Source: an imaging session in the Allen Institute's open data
# One picture in eight lets go: VIP interneurons in two visual areas of a mouse that worked, then quit

For an hour a mouse watched eight familiar photographs flash on a screen. The pictures held down the VIP interneurons of its visual cortex, but one held them far more loosely than the rest. While it repeated, the VIP cells of primary visual cortex grew more active, until after about six seconds they averaged roughly three times their usual level. The rise varied greatly in size, but it came in all 23 appearances, including those after the mouse had lost interest.

That loss of interest exposed a second surprise. With the animal sitting still, VIP cells at different depths answered arousal differently. When the pupil widened, the deeper cells tended to switch on, while many cells near the surface switched off.

## The cells and the experiment

VIP cells are inhibitory neurons named for vasoactive intestinal peptide, which they make. Other work has shown that they mainly inhibit somatostatin cells, which in turn inhibit the dendrites of excitatory neurons. Active VIP cells can therefore take a brake off the cortex. Somatostatin cells inhibit VIP cells in return, so the two compete. Running and arousal favour the VIP side, and strong visual patterns favour the somatostatin side.

Here a calcium indicator reported the activity of 87 VIP cells in a four-month-old male mouse, head-fixed on a wheel: 32 in primary visual cortex (V1) and 55 in the neighbouring lateromedial area (LM). The 46 "shallow" cells lay 75 to 150 micrometres below the surface, roughly in layer 1 and upper layer 2/3; the 15 in V1 all lay near 80. The 41 "deep" cells lay at 225 to 300 micrometres. Activity is given as the percentage by which a cell's fluorescence exceeded its resting level. "Inferred firing" is an estimate that removes the indicator's slow decay.

Each picture appeared for a quarter of a second, followed by half a second of grey. It repeated in a series that typically lasted 11 seconds, and the mouse earned water by licking when it changed. Occasionally a flash was left out. The mouse had seen these pictures in 16 earlier sessions, but omissions in only two. Five minutes of grey came before and after the task, and a 30-second film shown ten times closed the session.

The mouse worked for 45 minutes, eagerly but imprecisely. It caught 64 of 96 changes and also licked after a third of comparable unchanged flashes. Then it stopped, ignored all 85 remaining changes, and stood still for most of the last 15 minutes.

## 1. The stream of pictures holds VIP cells down

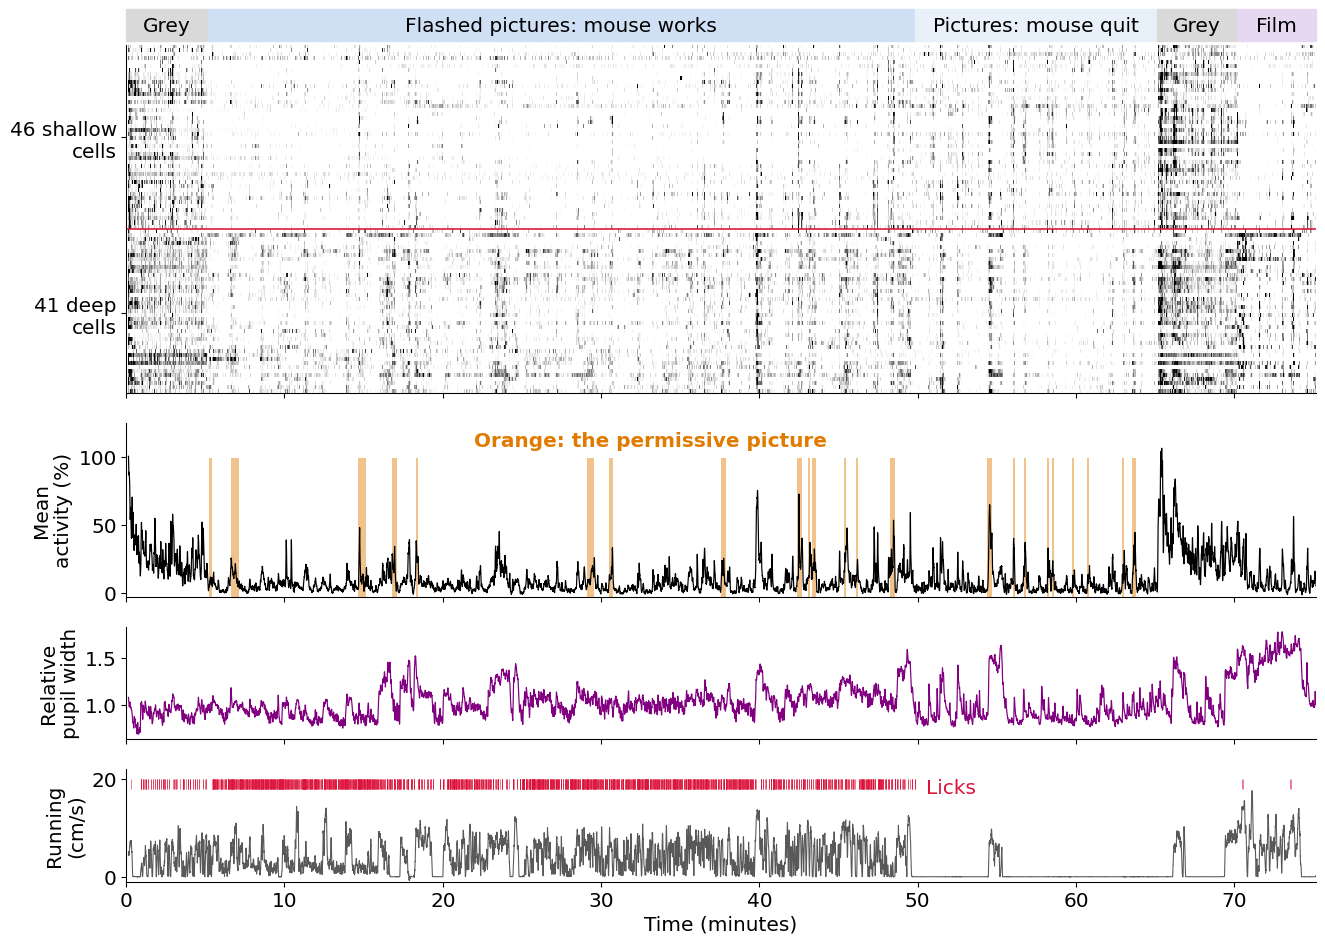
In the overview above, each row is a cell and darker means more active. The cells were busiest when there was nothing to see. They averaged 30% on the grey screen and 8% during the task, and 80 of the 87 were more active in both grey periods than in the adjoining part of the task. Running does not explain this: in the stationary mouse the levels were 33% and 6%.

Within 0.2 seconds of each flash, inferred firing fell to about a sixth of its peak. It then climbed until the next flash. Suppression by familiar pictures, with ramps between them, is the standard result in this task (Garrett and colleagues, eLife, 2020). The likely cause is that each picture recruits somatostatin cells, which were not recorded here.

Half a second of grey allows only a small part of the possible recovery. When the flashes ended for good, the population rose from 5% to 36% within three seconds and averaged 91% between ten and twenty seconds, before sagging. The mouse did not run during that single surge, although its pupil widened.

The events that mattered to the mouse did little. A change of picture added one or two percentage points to the population, raising roughly a quarter of the cells, mostly in LM. Rewards brought no population increase. Rewards do recruit most VIP cells early in the learning of an auditory task (Szadai and colleagues, eLife, 2022), so long practice may have removed that response.

## 2. One picture releases most of the population

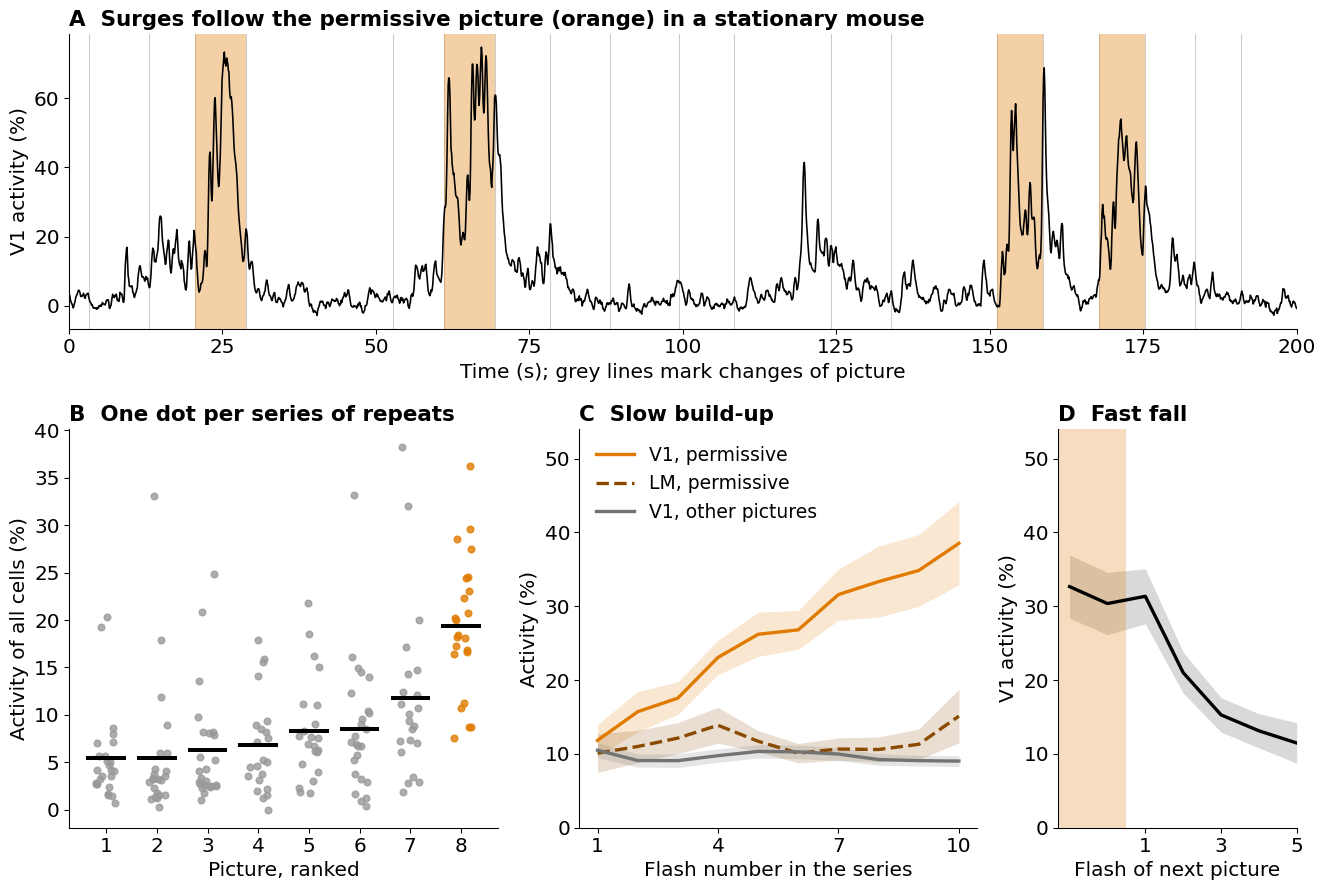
Between two and eight seconds into a series, the population averaged 19% under one picture, here called the permissive picture. Under the other seven it averaged 5% to 12% (panels A and B). None of 5,000 shuffles of the picture labels produced so high a value. It was the best picture for 59 of the 87 cells, where shuffled labels typically gave the winner 28. Shallow V1 cells gained most, about fivefold, and deep LM cells least, 1.7-fold. The picture stood alone only for shallow cells: a second picture released the deep cells almost as well.

The mouse's state does not account for the effect. Pupil width differed by only 1% between the permissive picture and the others, and running speed by 0.3 centimetres per second. The contrast was 19% against 10% while the mouse worked, and 18% against 5% when it had quit and was standing still.

This shared preference was the most stable part of the cells' tuning. Only 37 cells kept the same best picture in the earlier and later halves of the task, and for 33 of them it was the permissive one. A typical cell's profile across the eight pictures correlated at 0.58 between halves, and at about 0.3 without that picture.

The picture did not excite the cells in the ordinary sense. Each of its flashes still cut inferred firing, by 70% against 78% for the other pictures, and the cells still fired most at the end of the grey gap. The whole cycle simply ran at a level about four times higher. The cells that gained most also tended to be those most active on the blank screen (rank correlation 0.40).

The probable explanation is that this picture is a weak stimulus for these patches of cortex. VIP cells in V1 are known to favour low contrast, while somatostatin cells need high contrast (Millman and colleagues, eLife, 2020). A photograph that is bland in the relevant part of the visual field would recruit less inhibition. The pictures were not available for inspection, so this remains an inference.

While working, the mouse detected only 4 of 12 changes to this picture, against 60 of 84 changes to the others. That fits a weak stimulus, but with so few trials one picture in eight could fare this badly by chance.

## 3. In V1 the release builds slowly and ends quickly

Visual responses usually shrink with repetition. Under the permissive picture, V1 cells instead rose from 14% during the first two flashes to 36% during flashes seven to ten (panel C). The smooth average hides irregular surges, and single series gained anything from about 2 to 70 percentage points. Under the other pictures taken together the cells stayed at 10%. The second most permissive picture produced a smaller climb, from 11% to 19%, which suggests a graded property of pictures.

Lingering indicator signal is unlikely to be the cause, because inferred firing also tripled. Nor is reward, since the climb was just as large in the 17 unrewarded series. Arousal may add to it, but V1 still rose from 20% to 33% in the ten series during which the pupil shrank.

When another picture took over, most of the gain was gone within two or three flashes (panel D). LM behaved differently, taking its smaller step up within the first two flashes of the permissive picture. It then went only from 10% to 13%, a change too inconsistent to count.

One possible mechanism is a slow tipping of the contest between the two interneuron types. A weak picture drives somatostatin cells only slightly, repetition weakens that drive further, and the recovering VIP cells then suppress their rivals. A strong picture restores the old balance almost at once. This is a guess, but it predicts that somatostatin cells in V1 should fade over the same six seconds.

## 4. At rest, deep cells rise with arousal and many shallow cells pause

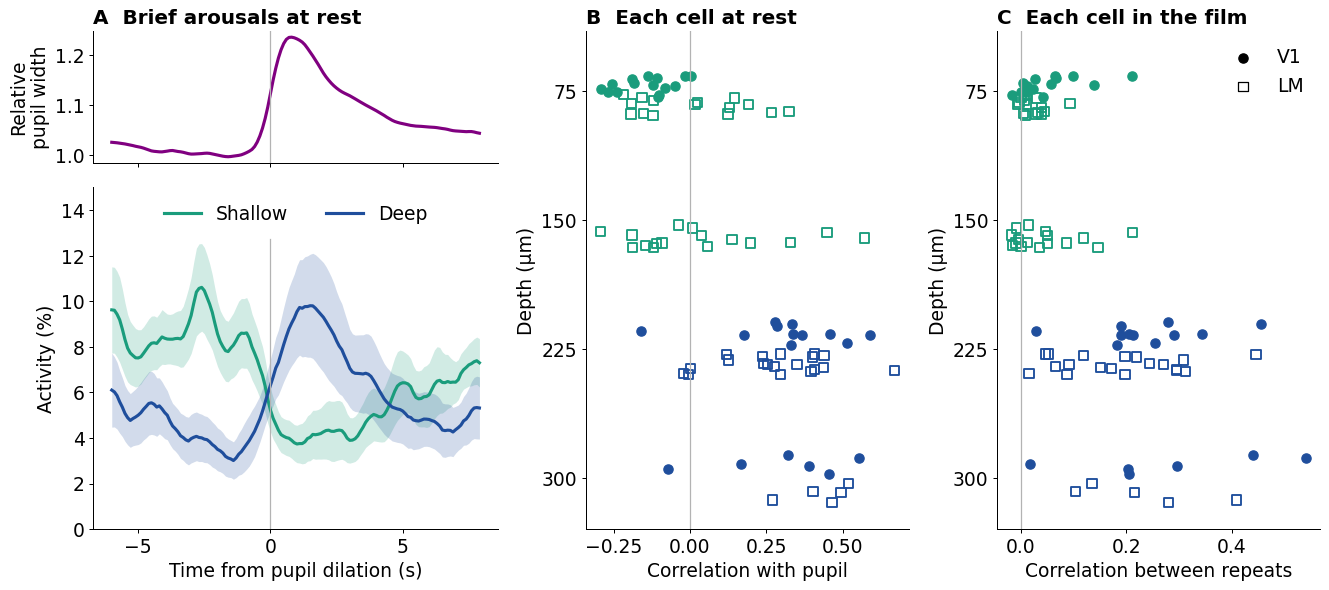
In nearly 13 minutes of stillness after the mouse quit, leaving aside the permissive picture, the pupil widened abruptly 37 times, by about a quarter. Across these brief arousals, deep cells rose from 4% to 9% while shallow cells fell from 9% to 4% (panel A). The deep population rose on 25 occasions, four of which supplied about two thirds of its average gain. The shallow population fell on 29. It had been unusually active in the seconds before the dilation, and stayed low for about three seconds after it.

Of the 41 deep cells, 36 followed the pupil significantly and one opposed it. Of the 46 shallow cells, 11 followed it and 19 opposed it (panel B). No shallow V1 cell followed the pupil, whereas shallow LM held both kinds. Each cell's relation to the pupil was stable, correlating at 0.83 between the two halves of the rest period and at 0.73 with rest on the grey screen. The brain barely moved sideways during rest, and inferred firing showed the same split.

For V1, depth mattered more than area. At rest, deep V1 rose and fell with deep LM, at a correlation of 0.79, yet was unrelated to the shallow cells directly above it, at 0.04. Shallow LM, however, was linked about equally to deep LM (0.44) and to shallow V1 (0.47).

The opposition belonged to rest. While the mouse worked, the two depths of V1 correlated at 0.47, and shallow cells were weakly positive with the pupil (median correlation 0.08, against 0.32 for deep cells). The deep population then tracked arousal far more closely than locomotion. Its correlation with the pupil was 0.49 after allowing for running, and its correlation with running was 0.09 after allowing for the pupil. After the mouse quit, deep cells dropped from 11% to 4%, while shallow cells stayed near the level they had reached late in the work.

Molecular subtypes may explain the split. Bugeon and colleagues (Nature, 2022) found that most VIP cells in V1 are more active during running, but that a reelin-expressing type, provisionally placed in layer 1, does the opposite. Across interneuron types, such differences went with the cells' acetylcholine receptors. The shallow cells that oppose the pupil here could be of that type, although their genes were not measured.

## 5. The film engages deep cells and suppresses shallow ones

The film divided the population along the same line (panel C above). Of the deep cells, 37 of 41 followed its time course reliably across repeats, against 13 of 46 shallow cells. The median correlation between repeats was 0.21 for deep cells and 0.03 for shallow cells.

Shallow cells fell from 28% on grey to 4% during the film, and lost three quarters of their inferred firing. Deep cells fell from 33% to 18% in fluorescence but on average lost none of their inferred firing. The mouse ran through most of the film, but it had begun running at the same speed on the grey screen, and shallow cells had then averaged 23%.

The animal's state probably sharpened the divide. In the last minute the mouse stopped and its pupil shrank. Deep V1 then lost 70% of its inferred firing, while shallow firing doubled, though to less than half its level on grey. Plausibly the deep cells receive more excitation, from both the scene and arousal, to set against inhibition that both groups share.

## 6. Deep V1 cells recover first when a flash is missing

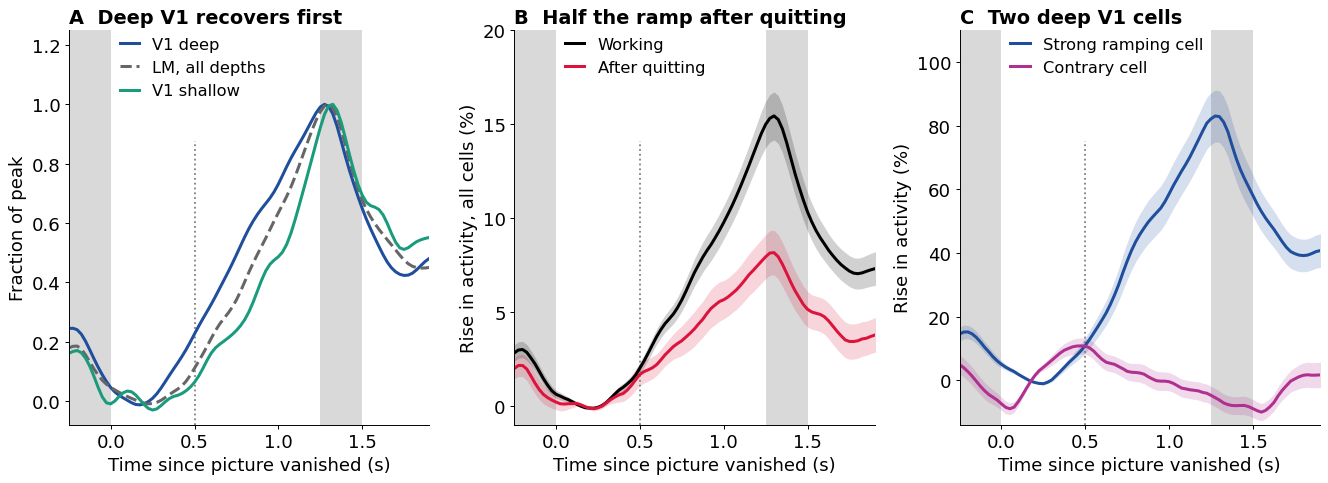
In the figure, grey bands mark pictures and the dotted line marks when the missing one was due. Across 163 omissions, 78 of the 87 cells climbed significantly, until the next picture cut them off.

The climb had an order (panel A). Deep V1 reached half its peak 0.76 seconds after the last picture vanished, LM at 0.89 seconds and shallow V1 at 1.01 seconds. That order held in both halves of the task, but LM showed no consistent order by depth. Individual cells kept their response size well between halves (rank correlation 0.78) and their timing poorly (0.27), so there is no evidence of a precise cell-by-cell sequence.

The ramp halved when the mouse quit (panel B). From the time the flash was due until the next one, the population gained 12 percentage points during work and 6 afterwards. It had been growing through the working period, which argues against a fading signal. It was also nearly full size, at 11 points, when the working mouse happened to stand still. Differences in pupil size and picture accounted for a little under half of the drop. The remainder, of borderline significance, may reflect engagement or satiety.

The ramp need not signal surprise. It began before the flash was due, passed that moment without a jump, and continued far higher when the flashes ended altogether. Electrical recordings in this task likewise show visual cortical firing ramping without interruption through omissions (Nitzan and Buzsáki, Science Advances, 2025). Recovery from inhibition, at a rate set by arousal, would explain these observations, although learned timing may contribute.

## 7. Nearby cells fluctuate together, most clearly in LM

In LM, cells at depths of 75 and 150 micrometres correlated at 0.29 when less than 150 micrometres apart sideways, and at 0.17 when more than 300 apart. These two depths were scanned at different instants, so light leaking between them is an unlikely cause. Deep LM cells showed a similar decline, from 0.34 to 0.20. Both gradients persisted on the blank screen, so they do not depend on neighbours seeing the same part of a picture. V1, with fewer cells, leaned the same way, so LM may not be special.

VIP activity in LM therefore has a local component a few hundred micrometres wide. Shared local input could produce it. So could mutual excitation, since some VIP cells release acetylcholine onto one another (Granger and colleagues, eLife, 2020).

## 8. Three cells went their own way

The most active cell during the task, in deep V1, was the only one that declined significantly during omissions (panel C above). It began rising as each picture vanished, peaked half a second later, and then fell while its neighbours climbed. A peak just when the next flash was due looks like prediction, but a response to the picture's disappearance explains it more simply. This cell favoured two pictures other than the permissive one, but its activity went above all with running. On the final grey screen it averaged about 150% during running and 13% during stillness; in the film, about 200% and 7%.

One shallow V1 cell averaged 10% while the mouse worked and about 250% over the final five minutes of grey. On the identical screen before the task it had averaged about 55%. Its resting brightness also grew by 70% over the hour, so drifting focus may account for part of this gain.

One shallow LM cell, usually almost silent, produced a single five-second episode that peaked near 440%, more than twice anything else it did in the task. The other LM cells stayed at rest, and no change, omission or reward fell within ten seconds. A self-sustaining depolarisation is one possible cause.

## What this suggests about the circuit

In this mouse, VIP activity depended strongly on how firmly the scene suppressed it. Most pictures suppressed it firmly, one only loosely, and a blank screen least. Arousal added to the activity of deep cells and, at rest, went with a pause in many shallow ones. If VIP cells take the brake off excitatory neurons here as they do elsewhere, V1 may be turning up its sensitivity over several seconds when its input stays weak.

That last step is conjecture, because neither somatostatin nor excitatory cells were recorded. The evidence also comes from one session, with one patch of each area and one episode of quitting. A patch that looks at another part of the screen might well be released by a different picture.

